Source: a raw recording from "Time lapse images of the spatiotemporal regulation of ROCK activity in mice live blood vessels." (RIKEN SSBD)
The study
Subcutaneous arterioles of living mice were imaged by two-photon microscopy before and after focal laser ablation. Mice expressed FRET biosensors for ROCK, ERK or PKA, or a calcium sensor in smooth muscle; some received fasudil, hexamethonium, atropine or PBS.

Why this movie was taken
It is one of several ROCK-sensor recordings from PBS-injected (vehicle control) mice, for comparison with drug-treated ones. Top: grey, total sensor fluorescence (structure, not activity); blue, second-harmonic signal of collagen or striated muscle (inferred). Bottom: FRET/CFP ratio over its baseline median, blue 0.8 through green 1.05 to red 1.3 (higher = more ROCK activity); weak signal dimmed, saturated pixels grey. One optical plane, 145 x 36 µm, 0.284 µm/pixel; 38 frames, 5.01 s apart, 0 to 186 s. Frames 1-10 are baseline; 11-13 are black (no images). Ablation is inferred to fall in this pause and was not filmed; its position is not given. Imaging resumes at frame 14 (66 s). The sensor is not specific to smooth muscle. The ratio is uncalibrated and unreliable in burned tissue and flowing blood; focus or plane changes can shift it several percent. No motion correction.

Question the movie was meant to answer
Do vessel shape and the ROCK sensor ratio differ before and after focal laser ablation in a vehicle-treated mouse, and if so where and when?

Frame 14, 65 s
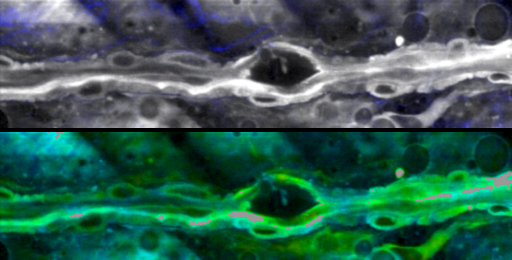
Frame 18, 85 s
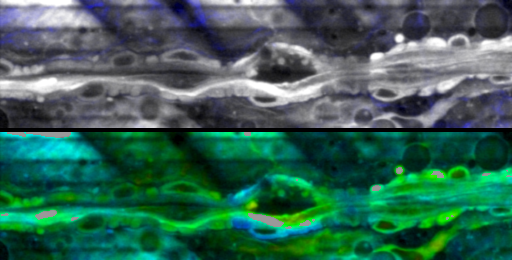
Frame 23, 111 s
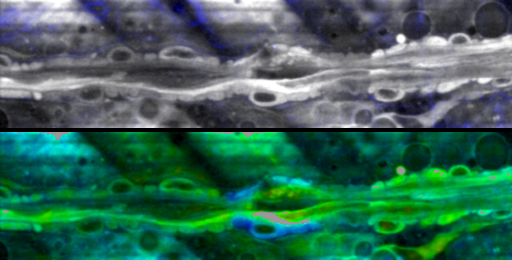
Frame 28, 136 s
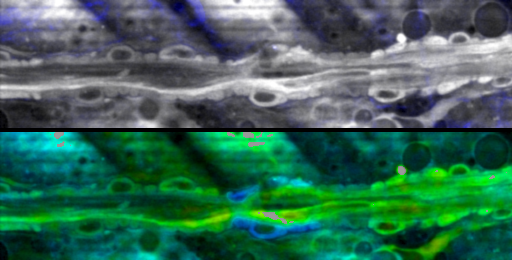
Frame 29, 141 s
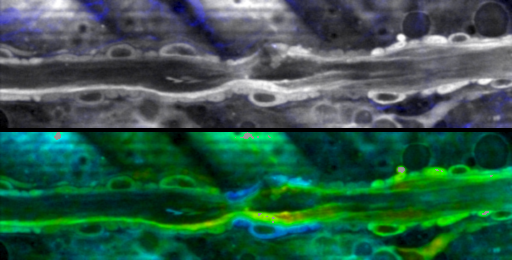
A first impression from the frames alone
The width profile inverts: the injured segment first resists closure, then its edge resists reopening. Seen: at 65-70 s both flanks are shut while the pocket is the widest part. From 146 s the flanks widen, but the throat at the pocket's edge remains the narrowest point to 186 s. It is formed by a low-ratio shoulder cell and a raised stretch of the opposite wall. Inference: injured muscle may have been unable to shorten at first, then become locked short (rigor-like, from lost ATP or sustained calcium) while healthy neighbours relaxed. Adherent material or swelling could narrow the throat instead. If the cells are locked short, a low ROCK ratio would coexist with persistent narrowing, so ROCK activity would not predict local tone there.

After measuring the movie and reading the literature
Burned artery: open pocket, then narrow neck
After a laser burn one small mouse artery closed except for a short pocket, and when flow returned a neck at one edge of that pocket became and stayed the narrowest place, although it was still slowly widening rather than locked shut.

What decides the cause could not be tested: there is no z-stack, dilator, calcium or ATP signal. What follows is geometry in one vessel and one plane.

When imaging resumed after the laser burn, the arteriole was closed on both sides of a short pocket. The pocket walls were 14.5 um apart, 0.84 of baseline, while the flanks were 2-6.5 um apart. About 75 s later flow returned, and a neck at the left edge of the pocket became the narrowest place. At the end it measured 8.5 um, 0.59 of baseline, against 0.82-1.00 on both sides and 0.72 at x 290 in the former pocket. Luminal edges agree for the neck and left flank, which were equally wide before injury. So the first reader's observation stands.

The reading that injured muscle first resists closing and then locks short is only partly supported. The pocket and the neck are different places, and the neck closed as far as the left flank did. Nor is it locked: it opened from 5.4 to 8.5 um in the last 50 s. After flow returned it grew by the same fraction as the left flank, although the near right flank, still shut at frame 28, grew far more. The neck's earlier delay is therefore a lag only against the left flank. My earlier estimate that the pocket shrank to a third was mostly brightening.

The narrowing is one-sided. The low-ratio shoulder is near its baseline height and the opposite wall is raised by 4.5-5 um. The ratio there fell after the neck was narrow, and in damaged cells may show sensor loss or death. It does not bear on whether ROCK predicts tone.

In five other movies, a late waist at the injured stretch appears in 2 of 3 that can be tested: 200707_01 and, confounded by burn ring and clot, 191212_6b. In 200604 the burned place ends widest, against the idea. A pocket between closed flanks appears in 2 of 5. Both halves in one vessel appear in 1 of 5, briefly.

The best inference, about even odds, is that contracted or damaged muscle at the pocket's edge reopened less than its neighbours. Swelling or heat-stiffening explains the one-sidedness better and is a strong rival. An oblique cut or adherent cells may add to it. Smoothing and display scaling could not make a difference of this size; the single plane could make part of it.

The record does not report it and the paper was not found. The nearest opened paper shows ischaemic pericytes staying constricted after reflow. What remains new is only the layout: open pocket, then a one-sided neck.

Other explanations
1. Swelling, oedema or heat-stiffening of the injured lower wall and tissue beneath: about 30%. For: one-sided narrowing, thick wall. Against: the wall appears to thin as the throat opens (9.9 um at frame 28 to 4.0 um at frame 38), but that thickness depends on brightness and fluctuates in the control place too (5.1, 3.7, 6.2 um).
2. Oblique cut or plane change: about 15% as main cause. For: single plane, haze in the throat, failed registration to baseline. Against: in-plane position stable within 0.5 px after injury; a matching waist in 200707_01.
3. Clot or adherent cells in the throat: about 10% as main cause. For: an attached bright object from frame 35. Against: widths were measured wall to wall and the throat was narrow earlier.
4. Rigor-like locking from ATP loss or sustained calcium (a special form of the main explanation): about 10%. Against: it widens by 3.1 um in 50 s. Partial locking cannot be excluded.
5. Pocket held open by gas, trapped blood or a blow-out instead of failed contraction: cannot be told apart; in 191212_6b a crescent vanishes in about two frames.
6. Low ratio as low ROCK activity: untested. It falls after narrowing, lies in damaged cells and covers the narrow throat and the wider pocket wall alike (hue 199-209 under the pocket), so sensor damage or death is as good.

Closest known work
Nearest opened: PMC6701129 (passages read): ischaemic retinal pericytes constrict capillaries through alpha-SMA and calcium; constrictions persist after recanalization and reverse with adenosine; it mentions pericytes dying in rigor, citing others. Same: mural narrowing outlasting reflow. Differs: capillary, ischaemia, about an hour, no burn. Left as new: only the layout in one burned arteriole, an open pocket with a one-sided neck at its edge.
PMC8947765 (passages read): renal pericytes keep capillaries constricted after ischaemia; Rho kinase block widens them. Differs: Rho kinase promotes narrowing there; organ and time scale.
PMC10942987 (passages read): smooth muscle calcium oscillation lost and no-reflow after arteriole occlusion; no focal burn.
PMC9481242 (abstract only): optogenetic arteriole constriction; no injury.
PMC7383902 (passages read): biosensor review; the passages do not treat ROCK in vasospasm.
PMC9225307 (passages read): no ablation result.
PMC3976267 could not be opened; recalled as the original rigor paper, untested.

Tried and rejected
Registration of baseline to post-injury frames failed (spurious 40 px), so axial matching is by landmarks, good to several pixels. A first half-maximum script gave missing or false widths. Path-tracked luminal edges were kept for x 60-250 only. After review, wall-peak profiles overturned two of my earlier claims: that the pocket shrank to a third, and that the deficit is even over the injured stretch. They also showed that the near right flank stayed shut as late as the throat. Peak widths in 191212_6b at x 350 jump to clot. Rigor lock as stated rejected. Ratio read only as display hue. PROCESSING: smoothing, gamma 0.7 and saturation can shift an edge by a pixel or two and make dark-area values unreliable, but not create a 4-5 um difference between places in the same frame; a single plane could produce part of it. No averaging, splicing or projection is involved.

